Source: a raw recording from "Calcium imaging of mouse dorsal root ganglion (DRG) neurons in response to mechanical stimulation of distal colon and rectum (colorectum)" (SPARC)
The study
The authors image mouse dorsal root ganglia (DRG) ex vivo, still connected to the colorectum, to characterise how colorectal sensory neurons respond to mechanical and chemical stimuli and where these neurons lie in thoracolumbar and lumbosacral ganglia.

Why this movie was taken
It is one of many recordings, each meant to capture a whole DRG during stimulation of the colorectum. This one is the T12 ganglion of mouse 20191203 (male, 9.4 weeks, saline group). From the file name, the stimulus is probably graded distension (steps from 15 to 60 mmHg); this is not certain, and onset times are not recorded. VGLUT2 neurons express GCaMP6f (brighter when calcium rises); only a small share of a ganglion's neurons serve the colon. Top panel: widefield fluorescence, reduced in size. Bottom panel: same field, aligned, showing each spot's rise over its baseline relative to its surroundings (black none, white 4%), lightly smoothed in space and time. It hides field-wide changes; focus shifts, movement, debris or dust can also light it up. 175 frames, 0 to 34.8 s, one kept in 20 of 3500, so brief events can be missed. Scale not recorded; the record's pixel size and frame rate do not fit this file. The recording was not chosen for its content and may be uneventful.

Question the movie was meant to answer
Do any neurons in this ganglion change their calcium signal during the recording, and if so, where and when?

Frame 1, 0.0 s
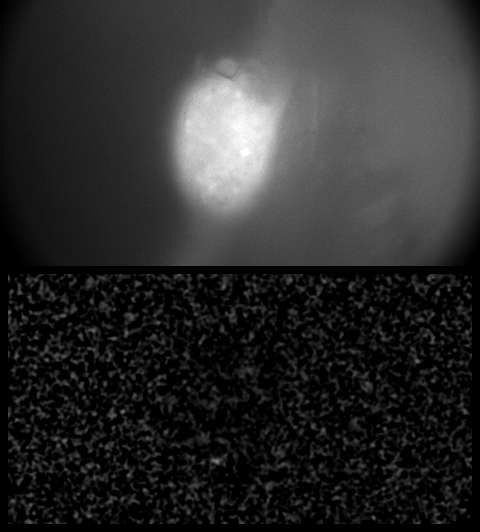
The T12 ganglion holds the cell bodies of sensory neurons whose axons split, one branch running to peripheral tissue and the other to the spinal cord. A small share of these neurons supply the colorectum. When the gut wall is stretched, mechanically gated channels in their endings depolarise the membrane, and spikes travel toward the cord. Spikes that also invade the cell body open voltage-gated calcium channels there, so GCaMP6f in the VGLUT2 neurons brightens within a fraction of a second, then fades as calcium is pumped out or stored. In a related preparation, GCaMP6f separated single spikes in these somata up to about 4 Hz, and faster firing merged into a raised level [PMC6513768]. The experiment, probably graded distension, asks which cell bodies respond.

At the start the ganglion is a bright oval of packed, GCaMP-expressing neurons, with dimmer tissue, probably nerve or root, continuing from its ends. A few cell bodies stand out, but steady brightness may reflect more indicator or higher resting calcium, so it does not show firing. The map of rise over baseline is mostly noise, somewhat weaker inside the bright ganglion than outside, so most neurons appear quiet. One small, weak spot near the ganglion's lower pole could be a neuron with slightly raised calcium, perhaps spontaneously active, but a single frame cannot separate that from slight movement or focus shift.

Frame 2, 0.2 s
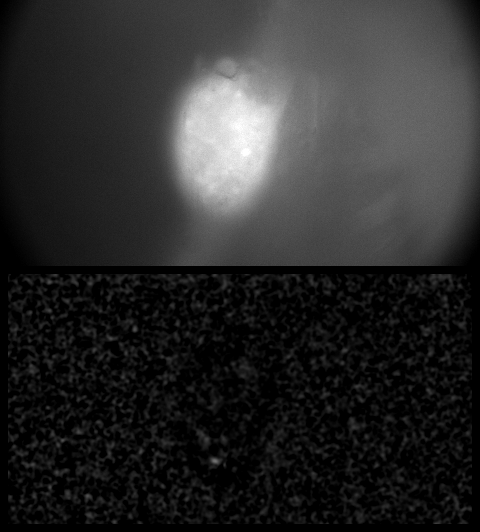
The ganglion as a whole stays quiet over these 0.2 s, with no new group of neurons raising calcium as a volley from a stretched gut might make them do. The one thing that holds is the weak spot near the lower pole. It keeps its place and roughly its strength while the surrounding noise changes pattern and fades, which makes a random fluctuation less likely.

If it is a neuron, its calcium is slightly above baseline and barely changing, as expected when GCaMP6f decays over a second or so after earlier spikes, or when slow spontaneous firing keeps topping it up. Temporal smoothing also carries signal between neighbouring frames, and a small focus or position shift at a cell's edge could look the same. A fainter patch beside it, toward the ganglion's flank, is too close to the noise to count as a second cell. Nothing here ties the spot to distension.

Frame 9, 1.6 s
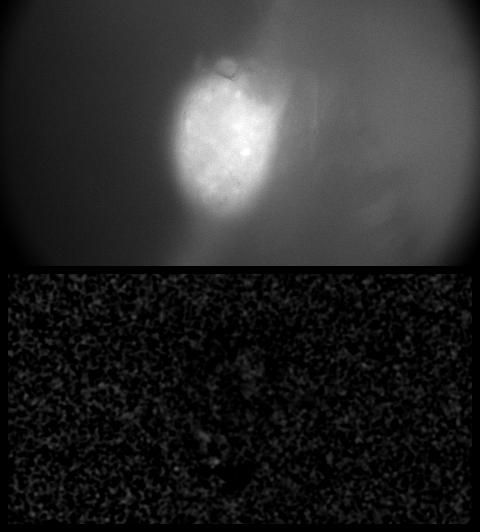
The ganglion stays quiet, and no cell body shows the fast calcium rise that a burst of spikes would produce. The spot near the lower pole dims slightly in the first half second or so, then holds at a weak level to 1.6 s. If it is a neuron, this might be calcium being cleared after earlier spikes, with slow firing or raised resting calcium keeping it above baseline. A single GCaMP6f transient would probably have faded further by now.

The patch beside it, toward the flank, which I had put too close to noise, recurs in the same place throughout, so it is probably a real local difference. It is elongated and irregular rather than a round soma, and it barely changes, which fits a slight focus or position offset at least as well as a second active neuron. A very faint, diffuse haze in the upper half of the ganglion has no cell-like outline. None of this suggests a response to distension.

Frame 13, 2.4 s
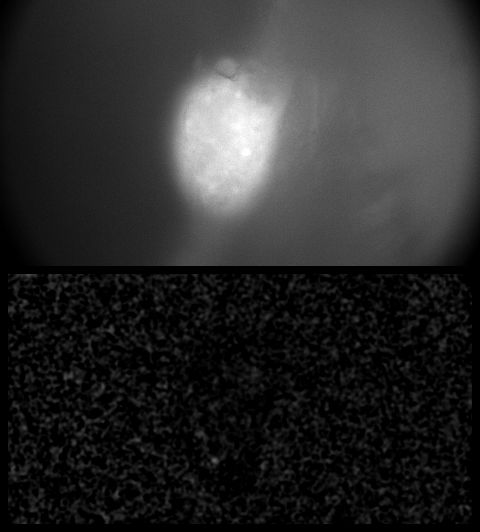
The ganglion's neurons remain quiet from 1.6 to 2.4 s, with no cell body showing the abrupt calcium rise expected if a volley of spikes arrived from the gut. The weak spot near the lower pole holds at about 1% over baseline and looks compact, while the patch beside it toward the flank and the haze in the upper half both fade toward noise.

The compact look does not make the spot a neuron, because at this strength noise can round or stretch its outline from frame to frame. It has now outlasted what a single GCaMP6f transient would usually allow, so if it is a neuron, slow ongoing firing or raised resting calcium is likelier than one burst. It has no clear onset or peak, however, so a steady offset at the edge of a brighter or darker structure remains possible, and nothing links it to distension.

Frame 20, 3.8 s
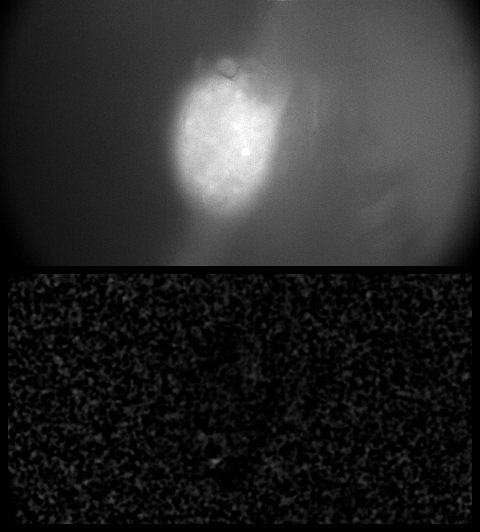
The ganglion's neurons stay quiet from 2.4 to 3.8 s. No cell body shows an abrupt calcium rise, so there is still no sign of spikes arriving from a stretched gut.

The weak spot near the lower pole persists at about the same strength, close to 1% over baseline, but from about 3.2 s its outline flattens from a compact dot into a short streak. A neuron's calcium can rise and fall, but its soma should keep its outline over a second. The change leans toward a slight position or focus shift at a contrast edge, although noise alone could distort so faint a signal and a weakly active neuron is not excluded. The patch toward the flank and the upper haze also come and go without cell-like outlines.

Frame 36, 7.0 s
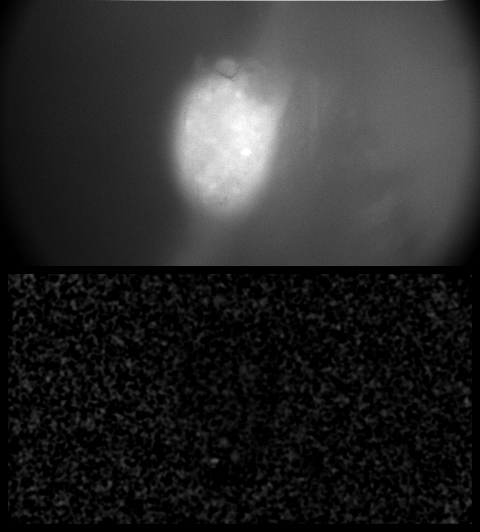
The ganglion's neurons stay quiet from 3.8 to 7.0 s, and no cell body shows a calcium rise that stands out from the noise. If the colon was being stretched in this period, any spikes reaching these cell bodies were too few to show here, but without a stimulus time this cannot be called a failure to respond.

The weak spot near the lower pole stays close to 1.1% over baseline until about 5.8 s, sags to about 0.7% near 6.4 s and is back near 0.8% at 7.0 s, while its outline switches between a compact dot and a short streak. Seven seconds without a clear rise and decay argues against a single burst. Since the start, the tissue at this pole has slid very slightly and steadily relative to the rest of the ganglion, which favours a shifting contrast edge, although slow tonic firing or raised resting calcium is not excluded. The neighbouring patch and the upper haze mostly fade toward noise, again without cell-like transients.

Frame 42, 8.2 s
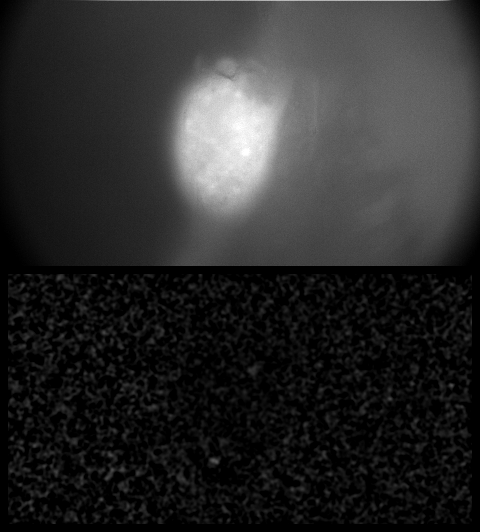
The ganglion's neurons remain quiet from 7.0 to 8.2 s, with no abrupt, soma-shaped calcium rise. The weak spot near the lower pole persists and looks slightly rounder and fuller in the last few tenths of a second. The difference is about the size of its earlier flicker, so it does not show a new burst of spikes. Eight seconds at nearly the same low level still fits slow tonic firing, raised resting calcium or a fixed offset at a cell's edge, and this interval does not separate them.

A faint patch stands out in the upper half of the ganglion at 8.2 s, close to where the earlier haze came and went. It is barely above the noise and has no clear outline. It could be the start of a weak calcium rise in one cell, but a small focus shift or noise is at least as likely. Growth into a compact soma followed by decay would favour a neuron.

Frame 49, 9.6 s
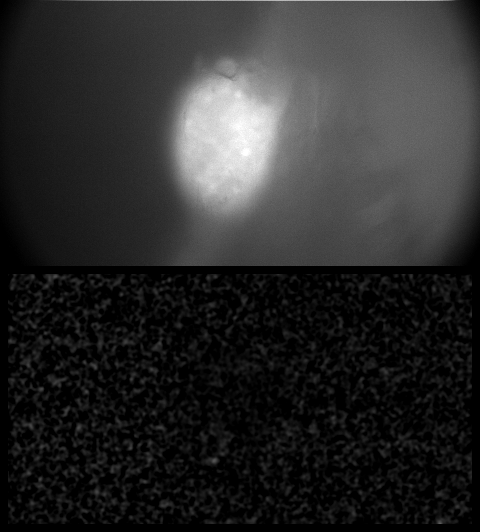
The ganglion's neurons stay quiet from 8.2 to 9.6 s, with no cell body showing the fast rise and slower decay of a spike-driven calcium transient. The faint upper patch that I flagged at 8.2 s sinks back toward the noise within a few tenths of a second and never becomes a compact soma, so noise or a slight focus shift explains it better than a neuron starting to fire.

The spot near the lower pole dims from about 8.8 s and ends as a weak, flattened streak amid faint, shapeless haze. If it is a neuron, its firing may have slowed, letting pumps bring calcium closer to baseline. But the loss is close to its earlier flicker, and haze appearing around it could equally come from a small focus or position change. No other cell changes with it, so nothing points to a volley from the colorectum.

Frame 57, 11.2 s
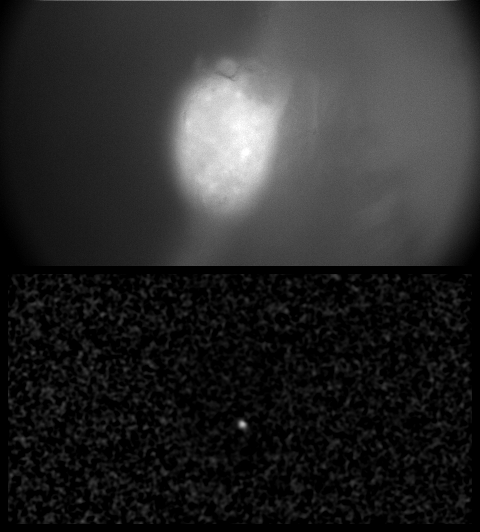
One neuron in the ganglion has probably just fired. A compact, round, soma-sized spot lights up in the lower-middle part, close beside the steadily bright cell body near one flank. It is absent at 10.6 s, clear at 11.0 s and brighter at 11.2 s, reaching roughly 3% over baseline. This fast rise fits spikes invading the soma and opening voltage-gated calcium channels. The true calcium change is probably larger, because out-of-focus light from neighbours dilutes it in widefield.

A bright cell's edge could produce a similar spot if the tissue shifted, but other bright cells show no matching change, so a real transient is likelier. Decay over the next second or so would strengthen that. A lone responder could be a colonic afferent driven by stretch, or a spontaneously active cell; the missing stimulus time leaves this open.

The lower-pole spot sinks nearly into the noise by about 10.6 s, so if it was a neuron, its calcium has returned close to baseline.

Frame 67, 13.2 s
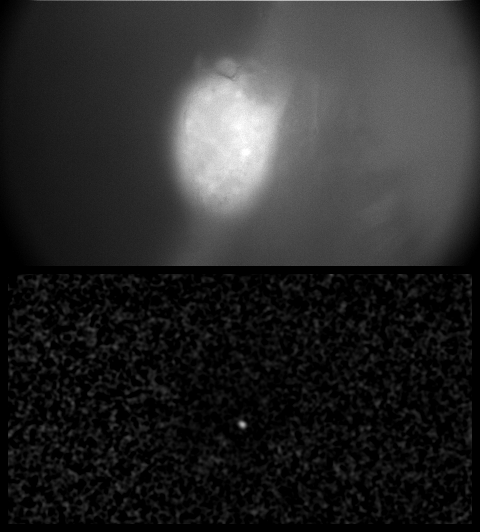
The neuron that lit up at 11 s is probably firing repeatedly, not in one brief volley. Its calcium keeps climbing until about 12.0 s, reaching close to 4% over baseline, dips at 12.4 to 12.6 s, recovers by 12.8 s and at 13.2 s is back near its 11.2 s level. A single brief volley should give one rise and a smooth GCaMP6f decay. Before smoothing, the soma's fluorescence also jumps between about 4 and 8% from one 0.2 s frame to the next, several times its resting noise. In similar ganglia GCaMP6f resolves single spikes up to about 4 Hz [PMC6513768], so this neuron probably fires slowly or in small groups, with pumps clearing part of the calcium in between.

The signal stays compact and fixed, and the ganglion as a whole holds its position, so tissue movement is unlikely. Its centre lies about one soma width from that of the steadily bright cell, so it is an adjoining neuron rather than that cell itself.

The lower-pole spot returns faintly at 11.6 to 11.8 s, then fades, within its earlier flicker. One sustained responder could be a stretch-sensitive colonic afferent or a spontaneously active neuron.

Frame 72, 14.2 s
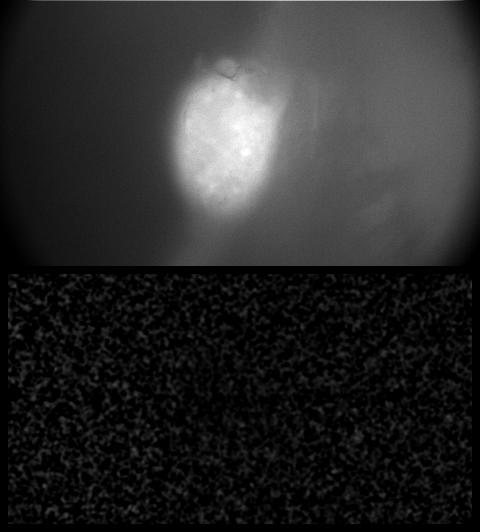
The neuron that became active at about 11 s has probably stopped firing, and its calcium is being cleared. Its signal falls smoothly from nearly 3% over baseline at 13.2 s, is less than half that by 13.6 s and is almost lost in the noise by 14.0 to 14.2 s. With no new spikes opening calcium channels, pumps and internal stores can return the soma to rest. This is the decay I was waiting for. Together with the fast onset and fixed, compact outline, it makes a real transient more likely than tissue movement, although a cell slipping back into place could also erase the spot.

Because calcium falls this quickly once it starts, the roughly two seconds of raised signal before it probably needed repeated spikes, not one slowly decaying burst. The steadily bright soma beside it looks unchanged, so that brightness reflects its baseline. No other cell joins in, and a brief distension response and a spontaneous burst remain equally possible.

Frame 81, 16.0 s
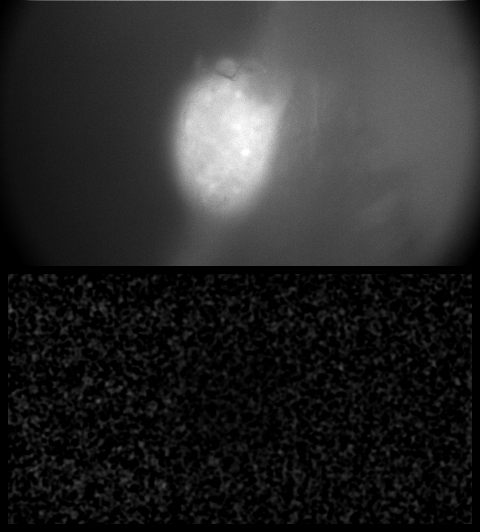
The neuron that was active from about 11 to 13.5 s returns fully to rest. A faint residue, about half a percent at 14.4 s, is gone by 15 s, and from then to 16.0 s its position shows nothing above the noise, so no further burst has brought in enough calcium to be seen. Its activity now looks like a single episode of about three seconds rather than the start of ongoing firing. If the gut was stretched, the stimulus may have ended or the ending may have adapted, but spontaneous firing that simply stopped would look the same.

The other neurons are quiet too, and the lower-pole spot no longer stands out. The specks that appear elsewhere change from frame to frame and are no stronger than those in the empty surroundings. Noise is weaker inside the bright ganglion than outside, so a transient like the earlier one should have been visible here. Weaker or very brief firing could still be missed.

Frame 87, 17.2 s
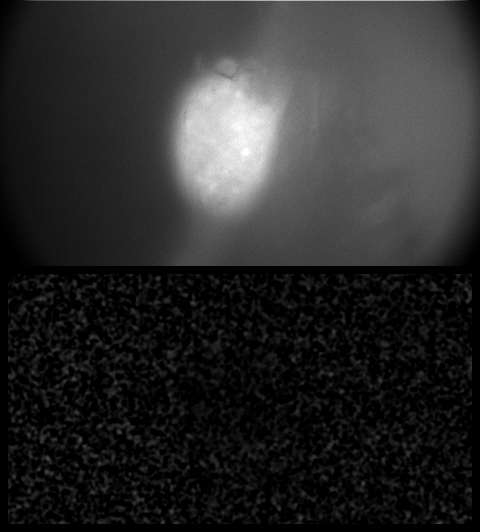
The ganglion's neurons stay at rest from 16.0 to 17.2 s. No cell body rises above the noise, and the strongest flicker lies in the dim surroundings outside the ganglion, where it changes from frame to frame and carries no biological meaning.

The neuron that was active from about 11 to 13.5 s has now been silent for roughly three seconds, about as long as its active episode lasted. This makes rapid, regular bursting less likely, but it does not exclude spontaneous firing at longer intervals or a single response to a stretch that has ended or to which the ending has adapted. The lower-pole spot has not returned either. Its slow loss over the first ten seconds, without a clear onset or peak, could reflect gradual drift or bleaching as easily as a neuron whose firing stopped.

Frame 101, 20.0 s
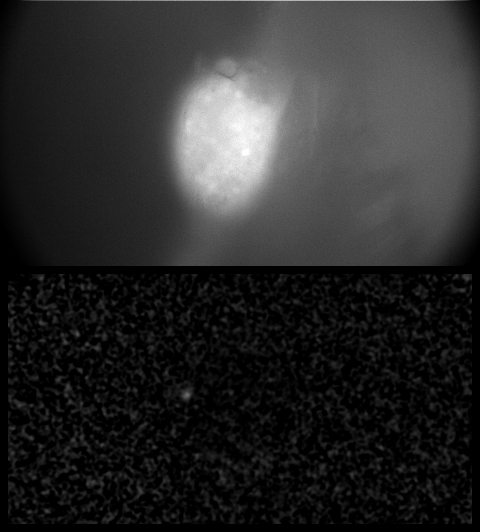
A second neuron has probably begun to fire, this time at the ganglion's edge, about midway along the flank opposite the cell that was active from about 11 to 13.5 s. Its position is at noise level until 19.0 s, shows a faint trace at 19.6 s and becomes a compact spot of roughly 2% over baseline at 20.0 s. That rise within half a second or so fits spikes invading the soma and letting calcium in; temporal smoothing may make the onset look earlier and more gradual than it was.

Brightness falls steeply at this edge, so a small tissue shift could mimic a rise, but it should light a strip along the margin rather than one round spot. Further growth, then decay in place, would support a neuron.

The first neuron stays silent, so the two cells do not share one volley. Graded distension could recruit afferents with different thresholds at different times, but independent spontaneous firing would look the same.

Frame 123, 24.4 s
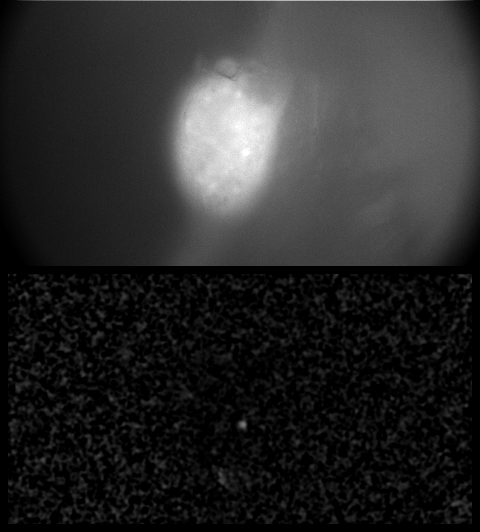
The neuron beside the steadily bright soma has probably begun firing again, about 11 s after its first episode ended. Its position is at noise level at 23.6 to 24.0 s but holds a compact spot of roughly 2% over baseline at 24.4 s. Recurrence in the same place makes a real, excitable cell more likely than a chance tissue shift. Repeated stretch of a colonic afferent and intermittent spontaneous firing both fit.

The flank neuron's calcium has meanwhile peaked near 20.8 s and fallen, but not all the way. It drops to about half by 22.8 s and from 23.4 to 24.4 s settles at roughly 0.5% over baseline, a third of its peak and still above its level before 19 s. The rise and slow fall in one place fit a soma whose spikes thin out, so a transient is now likelier than an edge artefact. The residue may mean sparse continuing firing or slow clearance. Its peak came when the first cell was silent, so the two probably do not share one drive.

A faint, irregular signal appears near the lower pole and is clear from about 21.4 s. It lies about two soma widths nearer the tip than the spot seen at the start, so it is not that spot returning. The early spot fades as this one grows, while the tissue there slides slowly, which fits a moving contrast edge better than two weakly active neurons.

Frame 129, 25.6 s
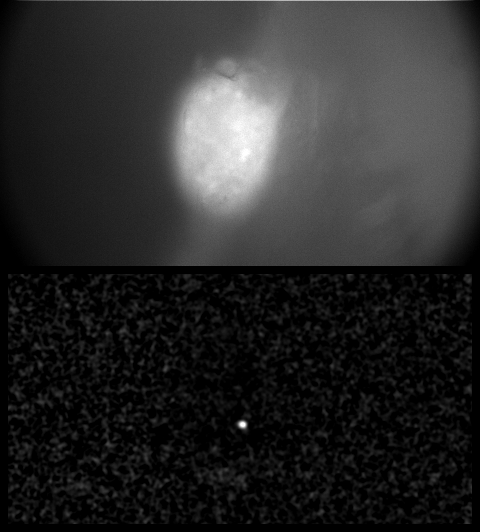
The neuron beside the steadily bright soma is firing again, probably in at least two bursts. Its calcium rises from about 2% over baseline at 24.4 s to a first peak at 24.6 s, sags by 25.0 s, then climbs to near the top of the map's range, close to 4%, by 25.6 s. Before smoothing, the sag is deep: the soma loses more than half of its first rise within 0.4 s. Clearance therefore outpaced calcium entry before a stronger run of spikes, as in the first episode, and reached about the same height.

The raw fluorescence brightens about one soma width from the centre of the steadily bright cell, in the same place as in the first episode, so the active neuron touches that cell but is separate from it. Its signal stays round and fixed, and the ganglion holds its position, which argues against tissue movement. The flank neuron's weak residue continues at about half a percent. The lower-pole signal spreads into shapeless haze, more like drift than a soma. Stretch-driven and spontaneous firing both remain possible.

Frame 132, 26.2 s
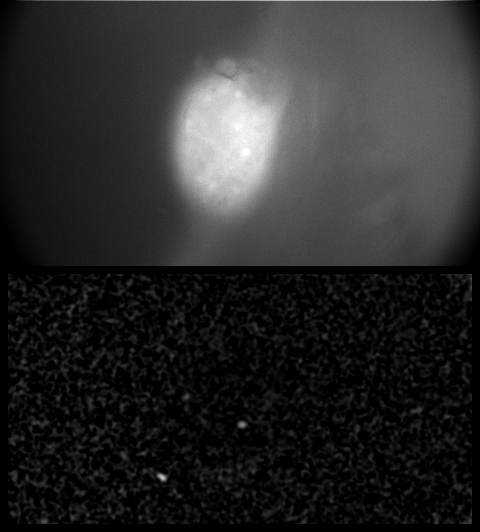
The neuron beside the steadily bright soma has probably stopped its strong run of spikes and is clearing calcium. Its signal is still near the top of the range at 25.8 s, then falls to about 2.5% over baseline at 26.0 s and 1.6% by 26.2 s, keeping its place and round outline. That steep, uninterrupted fall resembles the end of its first episode, so pumps are probably outpacing calcium entry. The peak at 25.6 s was about as high as the first episode's but briefer, which suggests a shorter run of similar intensity.

At the opposite margin, the flank neuron's signal climbs from about 0.4% at 25.8 s to 0.8% at 26.2 s, in the same place as its activity near 20 s. It may be starting to fire again, but the rise is small and needs further growth to be convincing.

The brightest new signal, an elongated streak, lies outside the ganglion in dark surroundings where no neuron cell bodies are evident, so drifting debris is likelier than a cell.

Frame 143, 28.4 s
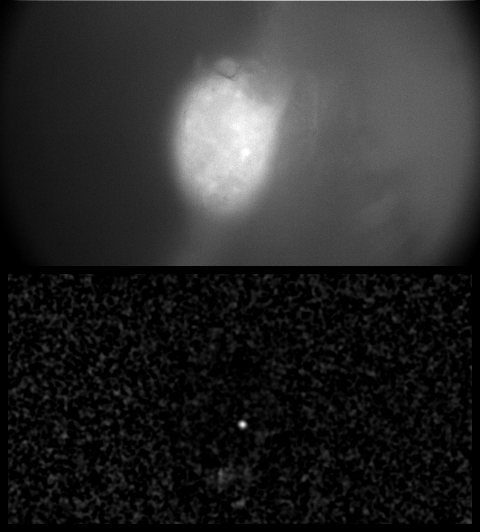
The neuron beside the steadily bright soma is still firing, probably in repeated bursts. Its calcium sags to about 1% over baseline at 26.4 s, climbs over the next second to near the top of the range at 27.4 s, dips to about 2% at 27.8 s, peaks again at 28.2 s and is near 3% at 28.4 s. The 26.2 s fall was therefore a pause, not the end of the run I had suggested. Each rebound means calcium entry again outpaced clearance, so spikes are probably grouped, with peaks one to two seconds apart. An ending under sustained stretch, or one pulled by gut contractions, could do this, as could intrinsic bursting.

The flank neuron probably fires again, weakly. It peaks at about 1% over baseline at 26.4 s, well above its noise and in its earlier place, dips, rises slightly at 27.2 to 27.4 s and only then returns to baseline, by about 28 s. Its activity has therefore overlapped with the first neuron's.

The streak outside the ganglion jumps to a new position and then vanishes, as drifting debris would. The lower-pole haze persists with an elongated core, which favours a slow position or focus shift over a firing soma.

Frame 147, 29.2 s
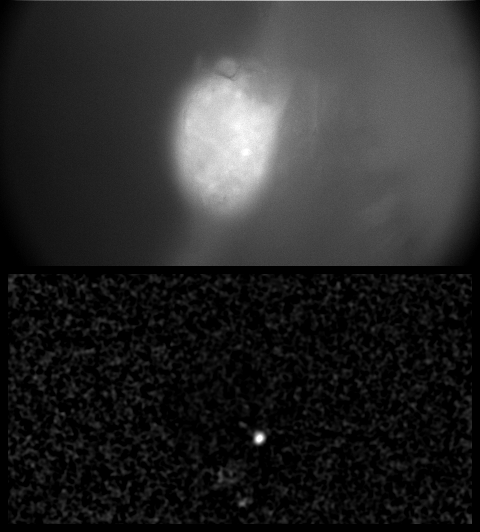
A third neuron has probably started firing just as its active neighbour winds down. It lies about three soma widths from the first cell, closer to the same flank. It is near noise until 28.4 s, reaches about 1% over baseline at 28.6 s and climbs steadily to the top of the range, 4% or more, by 29.2 s, which suggests a sustained run of spikes. Meanwhile the first cell drops from about 3% to 0.7%, so its pumps are clearing calcium, though a small remainder is left. Both spots are visible together at 28.6 to 28.8 s and neither moves, so this is not one cell sliding across.

Opposite changes in near neighbours argue against one shared volley. Stretch could recruit afferents with different thresholds or receptive fields in turn, but independent spontaneous firing is equally possible. The lower-pole haze persists, and a weak speck beyond that pole lies where no somata are evident, so drift or debris remains likelier there.

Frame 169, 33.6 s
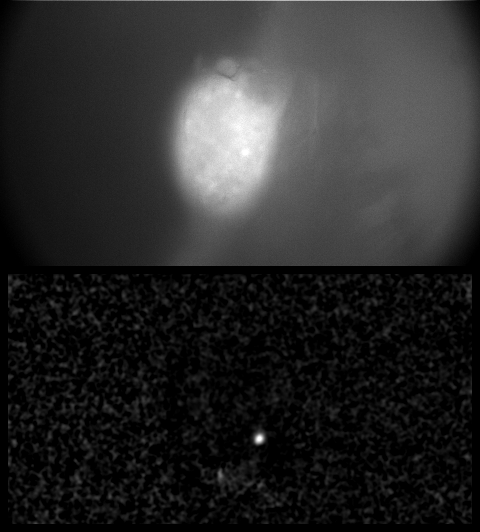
The third neuron is probably holding its calcium high through sustained firing. The map stays at its ceiling, 4% or more, from 29.2 to about 33.2 s, without the dips and rebounds of the cell beside the steadily bright soma. The unclipped fluorescence peaks near 8% above the surrounding tissue at 29.4 s, sinks slowly to about 6 to 7% and reaches about 5% at 33.6 s, when the map also leaves its ceiling. That first cell lost most of its calcium within about a second whenever firing paused, so if the two handle calcium similarly, more than four seconds of raised signal needs continuing spikes. In similar somata, firing at 8 Hz or faster merges into a raised level [PMC6513768]. A slowly adapting afferent under held stretch could fire this way, with the slow sag as adaptation, but so could a tonically active or injured neuron.

The first cell settles to rest by about 30.6 s and the flank neuron does not return, so the activity is now confined to one soma. The lower-pole haze keeps an elongated core, still better explained by drift, and the speck beyond that pole shifts position and is gone by about 30.6 s, as debris would.

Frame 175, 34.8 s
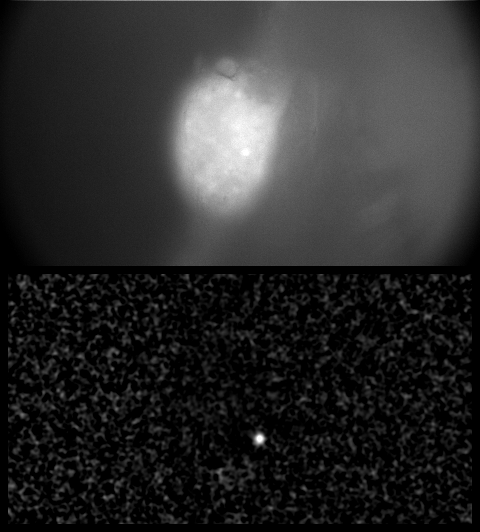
The third neuron's calcium dips and then recovers as the recording ends, so it probably keeps firing after a brief slowing. The decline hinted at by 33.6 s continues to about 34.0 s, when the map falls to about 3.5% over baseline. The unclipped fluorescence then stands about a third below its level a second earlier. By 34.6 s the map is back near its ceiling, and the soma ends at about three quarters of its early peak. A fall that reverses within half a second fits fewer spikes followed by more, with calcium entry again balancing clearance. Its response has lasted more than six seconds, and its end was not captured.

The other two neurons stay silent. The lower-pole haze remains shapeless and loses its elongated core at 34.8 s, when noise rises everywhere, probably because smoothing has fewer frames to average.

Overall, three neurons show calcium rises confined to a soma: two near one flank, strongly, and one on the opposite flank, more weakly and more slowly. Their staggered timing could reflect different stretch thresholds or independent spontaneous firing; without stimulus times, this recording cannot decide.

